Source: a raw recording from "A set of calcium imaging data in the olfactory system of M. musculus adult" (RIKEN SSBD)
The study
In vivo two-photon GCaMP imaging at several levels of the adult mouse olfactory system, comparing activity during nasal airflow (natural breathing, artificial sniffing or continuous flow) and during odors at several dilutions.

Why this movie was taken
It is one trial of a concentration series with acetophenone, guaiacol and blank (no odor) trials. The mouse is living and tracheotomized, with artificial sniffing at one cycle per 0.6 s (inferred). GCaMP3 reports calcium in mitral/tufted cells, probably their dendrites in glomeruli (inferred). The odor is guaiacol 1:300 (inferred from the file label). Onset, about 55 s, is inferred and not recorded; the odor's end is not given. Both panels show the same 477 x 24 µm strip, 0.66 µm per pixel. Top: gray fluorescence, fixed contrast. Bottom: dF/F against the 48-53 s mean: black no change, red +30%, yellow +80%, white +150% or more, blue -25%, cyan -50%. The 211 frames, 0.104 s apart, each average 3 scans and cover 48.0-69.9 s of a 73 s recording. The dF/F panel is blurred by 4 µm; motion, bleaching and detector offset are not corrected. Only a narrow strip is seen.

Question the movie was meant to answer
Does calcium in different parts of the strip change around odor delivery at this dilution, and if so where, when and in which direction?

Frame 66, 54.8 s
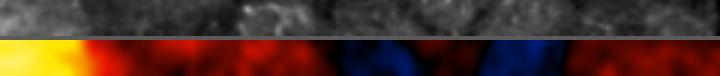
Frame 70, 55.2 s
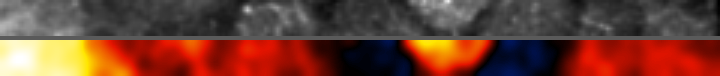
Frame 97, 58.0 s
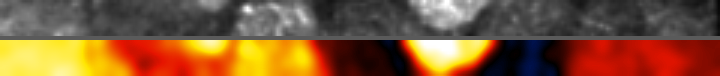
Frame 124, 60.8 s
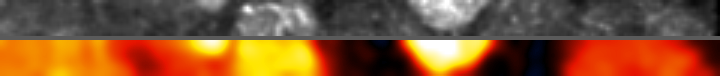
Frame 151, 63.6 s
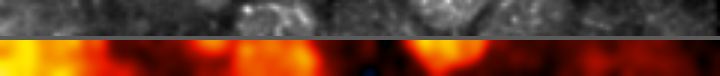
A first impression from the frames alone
A border band beside the end glomerulus has its own time course. Seen: at 54.8 s this tissue is a graded fringe. By 58.6-59.9 s it is a distinct band with its own outer edge. It has strengthened since the early sniffs while the end glomerulus has been losing signal. At 60.8 s, in the end glomerulus's trough, the two are about equally bright. The band then fades to a thin rim by about 62-65 s, while the end glomerulus keeps cycling. Stray light from the end glomerulus should scale with it and sag with it, so the opposite trend suggests another source. Inference: it could be juxtaglomerular cells, external tufted dendrites, or the edge of a late-recruited glomerulus above or below the plane. The notes treated this fringe as possible stray fluorescence.

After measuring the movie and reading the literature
A late, slow streak beside a glomerulus
In one of three guaiacol trials, the strongest, a thread about 6-8 micrometres wide beside a smell-processing cluster in a mouse's olfactory bulb brightened about two and a half seconds after the cluster and faded while the cluster was still bright; most of the glow around it is explained by the cluster and the general background.

The tests that would settle this could not be run: no z-stack, wider field, cell-type label or second 1:300 trial. The streak is seen in 1 of 3 guaiacol trials and 0 of the 4 other movies.

The reader noticed that tissue just outside the glomerulus at the strip's left end brightens while that glomerulus loses signal, then fades while the glomerulus keeps cycling. This is in the pixels, in raw fluorescence as well as dF/F. At 55.2-56.4 s the near glomerulus is up 69 counts and the streak 31; at 58-59.2 s both are at 55-56; by 66-69 s they are 29 and 10.

The tools add anatomy. Most of the fringe is a scaled mixture of the end glomerulus and slow neuropil (R2 0.96-0.98), so stray or diffuse fluorescence is right for most of this tissue. Inside it lies a streak 6-8 um wide, running down from the strip's top edge past a darker gap. After flank subtraction it half-rises at 57.3 s (endB 54.7 s) and half-decays at 65.4 s. Its late growth is 22.7; the adjoining window has 8.9 and the other 20 positions at most 1.9. Five flank choices all leave 23-32 counts late, though the early value and exact lag vary.

The other trials argue against stray light. At 1:2700 and 1:8100 the end glomerulus responds as strongly, yet the streak excess is 3.2 and 1.6 against 27, within what other positions give. A faint baseline ridge lies there in 5 of 5 movies.

Could processing have made it? Averaging three scans and light smoothing cannot give one narrow place a different seconds-long course; dF/F against a dim baseline exaggerates brightness, but the trend is in raw counts. The narrow strip does hide what the streak joins. Sub-pixel shifts were incoherent and one of three puncta dimmed briefly, so a small focus change is unlikely, not excluded.

Against a special source: all nine visible regions together fit the unsubtracted streak with R2 0.93-0.94 (0.72-0.81 after subtraction), so it resembles other late regions. The simplest reading, inferred, is a dendrite or thin cell edge of a late-recruited glomerulus outside the view. The clipped domain rises similarly but falls faster, so parentage is open.

Slowly increasing responses recruited at high concentration beside adapting glomeruli are already described (PMC8059884), and tufted cells of one glomerulus differ in timing (PMC6597857). What is left as new is one thin process in one trial. The source paper was not available.

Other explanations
1. Stray light from the end glomerulus plus neuropil: explains most of the fringe (about 0.85 for that part) but not the streak top; the end glomerulus is as strong at 1:2700 and 1:8100, without the streak. For the streak about 0.05.
2. Low baseline or detector offset: real for display (flanks ~11, endB ~17 counts) but the opposite trend is in raw dF. About 0.02 as the whole cause.
3. Edge of a late glomerulus above the top edge or off-plane rather than one process: brightest at the clipped edge, and its timing resembles other late regions. About 0.25.
4. Juxtaglomerular interneuron or glia: possible only if the label is not M/T-restricted, itself inferred. About 0.1.
5. Movement or focus: sub-pixel shifts reach 0.66 px (0.4 um) but have opposite signs in the two test regions, so look response-driven. One of three reference puncta loses up to 5.5 of 18.5 counts at 56-59 s but is back by 61 s, when the streak is still 25; the other two change by less than 3. A small z-shift is not excluded. About 0.04.

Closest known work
Nearest: PMC8059884 (opened by passages): glutamate and calcium on M/T dendrites; higher concentration increases adaptation in strongly responsive glomeruli and recruits slowly increasing responses in weakly responsive ones in the same field. Same: adapting glomerulus beside a facilitating signal at high concentration. Left as new: only that it is seen in a thin process in the gap, in one trial.
PMC6597857 (opened by passages): superficial tufted cells, including sister cells, differ in latency and duration to one inhalation. Differs: hundreds of ms, somata.
PMC3578271 (opened by passages): about 80% of responding juxtaglomerular cells lie within 20 um of their glomerulus; more respond at higher concentration. Differs: cells mostly match their glomerulus; this streak does not.
PMC6397951 (opened by passages): juxtaglomerular onset latency is set by the associated glomerulus (overall spread ~150 ms). A lag over 1 s hints at a different parent glomerulus (inference).
PMC5890244 (opened by passages): sister M/T cells give diverse, concentration-dependent responses; electrophysiology.
PMC3610170 (opened by passages): diffuse odor signal attributed to M/T lateral dendrites in anesthetized mice; relevant to the ordinary fringe.

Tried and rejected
- End glomerulus alone (R2 0.67) and endA+endB+gap+outer+neuropil (0.79) for the streak top: rejected.
- Adding the clipped domain (0.906) or wedge (0.912): helps, leaves residuals of +8 to +10 then -7 (clipped domain). All nine regions: 0.933-0.943, residuals up to 6.3; unconstrained weights are partly negative. This counts against a unique time course.
- First-draft claim of a weak late repeat at 1:2700: withdrawn; inside the null.
- NMF with 5 components did not isolate the streak cleanly.
- Acetophenone: flank subtraction gives -12.5 at 55.2-56.4 s because the neuropil gradient is steep; only its late value is used, so this trial is a weak control.
- First drift script failed; replaced by checks.
- Not possible here: z-stack, wider field, second 1:300 trial, cell-type label.

